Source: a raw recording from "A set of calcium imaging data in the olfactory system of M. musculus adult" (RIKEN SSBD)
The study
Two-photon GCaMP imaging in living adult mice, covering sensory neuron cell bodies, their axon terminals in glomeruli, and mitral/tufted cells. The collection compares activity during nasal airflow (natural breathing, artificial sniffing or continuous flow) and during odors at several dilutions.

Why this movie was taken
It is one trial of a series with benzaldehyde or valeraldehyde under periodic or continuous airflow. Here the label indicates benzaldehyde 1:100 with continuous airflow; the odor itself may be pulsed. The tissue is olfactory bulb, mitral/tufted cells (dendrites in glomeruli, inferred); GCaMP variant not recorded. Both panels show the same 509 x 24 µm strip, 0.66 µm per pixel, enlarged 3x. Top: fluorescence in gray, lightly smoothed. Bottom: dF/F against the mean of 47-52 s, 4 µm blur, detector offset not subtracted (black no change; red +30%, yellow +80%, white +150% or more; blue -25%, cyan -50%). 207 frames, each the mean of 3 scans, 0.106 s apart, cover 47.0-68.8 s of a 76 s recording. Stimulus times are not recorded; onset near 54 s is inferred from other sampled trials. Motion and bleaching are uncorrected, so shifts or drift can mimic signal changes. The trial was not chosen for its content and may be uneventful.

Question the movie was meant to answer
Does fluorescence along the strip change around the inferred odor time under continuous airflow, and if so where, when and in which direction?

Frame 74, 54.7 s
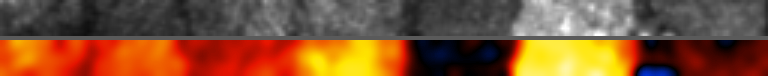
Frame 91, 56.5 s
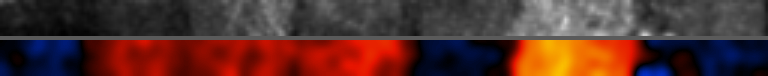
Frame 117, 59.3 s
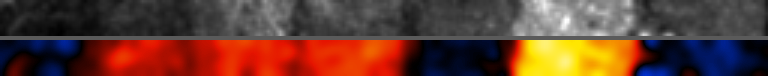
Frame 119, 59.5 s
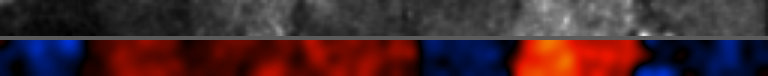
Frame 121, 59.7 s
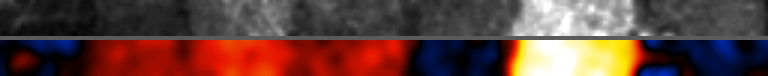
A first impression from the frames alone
Two temporal response classes alternate along the strip. The frames suggest two classes, which the notes describe only piecemeal. The strong responder and the oblique-process territory pulse deeply, have no outsized first burst relative to later ones, and are at or below baseline soon after the last burst. Mid-strip and the dim neuropil next to the far end have a large first burst (55.0 s), shrink strongly, are modulated less deeply, and stay above baseline at 60.7-61.3 s, when the oblique-process territory between them is already at or below it. The spatial order is sustained, phasic, sustained, gap, phasic, so a gradient of odor, focus or illumination cannot easily produce it. Known biology offers receptor adaptation, transmitter depression, local inhibition and differing mitral versus tufted contributions. Which of these applies is inference. Membership of the dim neuropil is less certain because its signal is weak.

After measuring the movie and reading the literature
Neighbouring glomeruli adapt differently, depending on the odor
Neighbouring patches of a mouse's smell-processing brain area reacted differently to the same repeated smell, some fading after the first pulse while one kept pulsing; three patches that faded did not fade to a second smell.

Two limits first. Valeraldehyde movies all follow the benzaldehyde ones in file number, so odor and session time are confounded, and all data come from one strip, probably one animal. Interleaved odors, other dilutions and input imaging were not available.

Benzaldehyde arrives as ten bursts about 0.6 s apart, and neighbouring territories of mitral/tufted dendrites handle the train differently. The strong responder keeps 92% of its first peak to bursts 8-10; the oblique territory keeps about half, the dim neuropil a quarter and mid-strip a sixth, in the same order in 2 of 2 movies. Mid-strip and the strong responder start about equally large, so size does not decide who fades. Cycle areas, pixel medians and shifted regions give the same order, so burst sampling by three-scan averaging, pixel clipping and small misplacement did not make it. Nor did odor run-down: the strong responder holds in the same frames.

Two classes are supported in 1 of 2 movies. Position-blind clustering gives the proposed split in trial 42; in trial 41 it joins dim with oblique. Burst phase also sets dim beside oblique. But a true continuum is not proven either: removing 10-20% of mid's trace, as light spread might require, raises oblique from about 0.5 to 0.62-0.93. Lingering signal is clear in mid-strip only; dim's could be drift.

The informative test was the other odor. In 4 of 4 valeraldehyde movies dim and mid largely sustain (0.93-0.96, 0.80-0.99) and the far end grows. Three of the four territories that answer both odors thus change behaviour. The fourth, oblique, shows no clear change, and its valeraldehyde decline shrinks after drift correction. The strong responder does not answer valeraldehyde clearly and cannot be tested. A fixed property of tissue, cell type or optics is therefore unlikely for far, dim and mid. I claim no wider group.

The best explanation is odor- and territory-specific short-term adaptation (about 75%). Seen: the fading and its change with odor. Untested: that territories are single glomeruli, and whether fading begins in receptor neurons, at their terminals or by bulbar inhibition. Far's fall below baseline hints at inhibition, but drift contributes.

This is known biology. PMC8059884, the nearest paper opened, describes sustained, adapting and facilitating responses that vary with glomerulus, odor and concentration; PMC8474650 shows heterogeneous mitral/tufted adaptation. What is left is this instance. The record has no paper text, and the likely source, Iwata et al. 2017, could not be read.

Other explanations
1. Receptor or terminal adaptation, as against bulbar inhibition: both are causes of the best explanation, undecided (about even), not tested here. For the first, PMC8059884 reports more adaptation at higher concentration and matched glutamate and calcium dynamics. For the second, far falls below baseline (though drift contributes) and PMC8474650 reports output adapting more than input.
2. Two fixed classes set by glomerulus or mitral/tufted identity. Against: 3 of 4 testable territories change with odor. About 7%.
3. State or preparation change between benzaldehyde and valeraldehyde trials. Not excluded by order; against: 2 of 2 and 4 of 4 movies agree within odor, and far, dim and mid respond differently while strong loses its response, as odor tuning predicts. About 10%.
4. Drift, bleaching or focus. Below 3% for strong against mid; likely matters for far, for oblique with valeraldehyde and for dim's tail (about 50%).
5. Light spread from mid. Cannot explain mid's 0.17 or the odor switch in mid; may produce part of oblique's 0.5. Dim is some 86 um from mid with oblique between, so less likely there (inference).
6. Odor pulses running down: strong holds 0.92 in the same frames. Below 3%.
7. GCaMP kinetics or saturation: mid and strong start equal and mid sustains with valeraldehyde. Below 5%.

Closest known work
Nearest opened: PMC8059884 (passages). Glutamate onto mitral/tufted dendrites, and calcium in the same glomeruli: inhalation-locked sustained, transient, adapting and facilitating responses differ between glomeruli for one odor and between odors for one glomerulus; higher concentration favours adaptation. Same phenomenon. Differs: inhalation-paced, other odors, mainly a glutamate sensor. Left as new: only this instance, benzaldehyde against valeraldehyde under (labelled) continuous airflow, in one strip.

PMC8474650 (opened, passages): mitral/tufted output adapts to repeated 3 s odors while input is fairly stable; outputs are heterogeneous between glomeruli in one trial. Differs: 6 s gaps.

PMC4672005 (opened, passages): mitral/tufted unit profiles change with concentration and adaptation. Differs: units.

PMC8127944 (opened, passages): mitral/tufted glomeruli follow plumes, strongest responders best. Differs: wide-field, plumes.

PMC4585128 (abstract only): habituation after 30 s attributed to reduced peripheral input.

Lecoq et al. 2009 (title in reference lists; not opened).

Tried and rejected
Strips registered by baseline profile (shifts 0-20 px, r 0.89-1.0), so focus may differ slightly between movies. Modulation-depth ratios for far, gap, edge and non-responders discarded (peaks near zero). Half-decay after the last burst (0.20-0.38 s with benzaldehyde) separates mid only in trial 41. Phase wraps at 0.6 s; only differences within a movie are used. Mid's valeraldehyde ratio depends on the measure: peak 0.80-1.00, cycle area late/first 1.37, 1.43, 0.90 and late/second 0.94, 0.90, 0.70 (movies 44, 45, 46), so periodic-airflow trials show mild fading. Oblique in periodic trials has strong baseline pulsing (sd 0.06-0.07) and its cycle area there (0.33) was not relied on.

